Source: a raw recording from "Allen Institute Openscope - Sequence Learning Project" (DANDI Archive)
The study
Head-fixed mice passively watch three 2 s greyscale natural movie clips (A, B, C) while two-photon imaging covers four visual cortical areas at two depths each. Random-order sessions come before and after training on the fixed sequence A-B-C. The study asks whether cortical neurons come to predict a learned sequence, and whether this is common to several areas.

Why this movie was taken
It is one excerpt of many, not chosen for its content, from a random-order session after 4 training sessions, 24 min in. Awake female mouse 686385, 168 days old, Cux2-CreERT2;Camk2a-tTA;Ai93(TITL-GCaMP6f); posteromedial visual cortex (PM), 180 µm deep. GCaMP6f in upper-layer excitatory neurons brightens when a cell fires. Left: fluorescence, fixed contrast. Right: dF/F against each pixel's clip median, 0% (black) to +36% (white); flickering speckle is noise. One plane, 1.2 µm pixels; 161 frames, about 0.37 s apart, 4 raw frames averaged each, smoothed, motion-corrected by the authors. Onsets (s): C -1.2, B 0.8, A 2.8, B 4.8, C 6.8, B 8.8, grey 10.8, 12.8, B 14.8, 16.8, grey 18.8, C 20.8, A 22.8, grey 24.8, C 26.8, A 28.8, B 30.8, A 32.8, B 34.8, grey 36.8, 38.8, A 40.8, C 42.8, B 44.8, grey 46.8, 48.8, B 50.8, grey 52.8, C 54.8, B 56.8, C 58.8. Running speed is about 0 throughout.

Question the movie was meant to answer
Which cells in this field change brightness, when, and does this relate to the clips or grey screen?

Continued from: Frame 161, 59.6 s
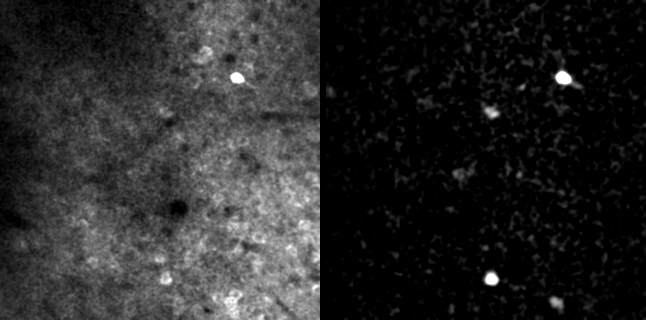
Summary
Layer 2/3 excitatory neurons in PM combine input from V1, thalamus and other cortical areas. Their spikes admit calcium, which brightens GCaMP6f in the soma and sometimes in a process. Activity here stayed sparse: a few cells flared for one to three samples, then others took over, and the field was nearly silent at times (25.3, 42.8, 54.4 s). The same two widely separated neurons fired at A's opening in all five As, weakly at 33.1 s, and a thin process rose at the end of all five (4.5, 24.6, 30.5, 34.6, 42.5 s). One upper-edge cell fired about 1 s into six of ten Bs and at no other time (9.7, 15.6, 17.9, 35.7, 45.8, 57.7 s); the cell at 52.1 s is a neighbour. One or both of two somata near the central vessel fired late in four of five complete Cs (8.2-8.6, 22.3, 28.3, 56.2-56.6 s). A strong left-hand pair at 43.6 s did not recur together. Grey did not silence PM (11.2-12.7, 37.2-39.5, 53.2-54.0 s). With running near zero, locomotion cannot explain the events.

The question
Largely yes for a few cells. The A-opening pair fired after B, C and grey, so A's content is the likely drive. The mid-B and late-C cells are also locked to clip phase, but miss some repeats. In a training recording of what looks like this field four days earlier, cells at the matching places also fired at A's opening and late in C, and the vessel-shadow cell active at 1.9-2.2 s fired about 1.4 s into some Bs, so these preferences seem stable. One cell beside the upper-right vessel began firing 0.4 s into two of five greys after B (11.2, 37.2 s) but at most weakly in the other three; that could be an unreliable offset response, a missing expected C, or spontaneous firing. Many other events did not repeat. One minute, with few repeats and no pre-training comparison, cannot show learned prediction.

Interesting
1. Locked responses occupy different phases: A's opening and end, mid-B and late C. In other work nearly all AM-PM neurons were modulated by a movie, each by several short segments [PMC10619982], so different PM cells here may mark different moments. Fairly sure for A, moderately for mid-B and late C. Test with many repeats, tracked cells and clips with shuffled frames.

2. The haze between somata swings from about 5% below to 6% above its median without measurable tissue shift, and vessel lumens barely follow, so movement or stray screen light is unlikely to dominate. On average it is low in A and high about 0.5-1 s into C and 1 s into B, but it also changes in steady grey (49.2-49.9 s). It probably reports shared activity of dendrites and axons, partly clip-driven; V1 neuropil responds to visual stimuli more reliably than nearby somata [PMC5519560]. Moderately sure; small depth movement and excitation changes are not excluded. Test with a calcium-independent red marker and pupil or body video.

3. The far-side cell by the upper-right vessel that saturates at 59.6 s is bright even near its median, and looks filled rather than ring-shaped at 42.8 s. High indicator expression, indicator in the nucleus or simply the optical section could explain it. Low confidence. Test with a high-resolution stack and a nuclear label, and compare its calcium decay with its neighbours'.

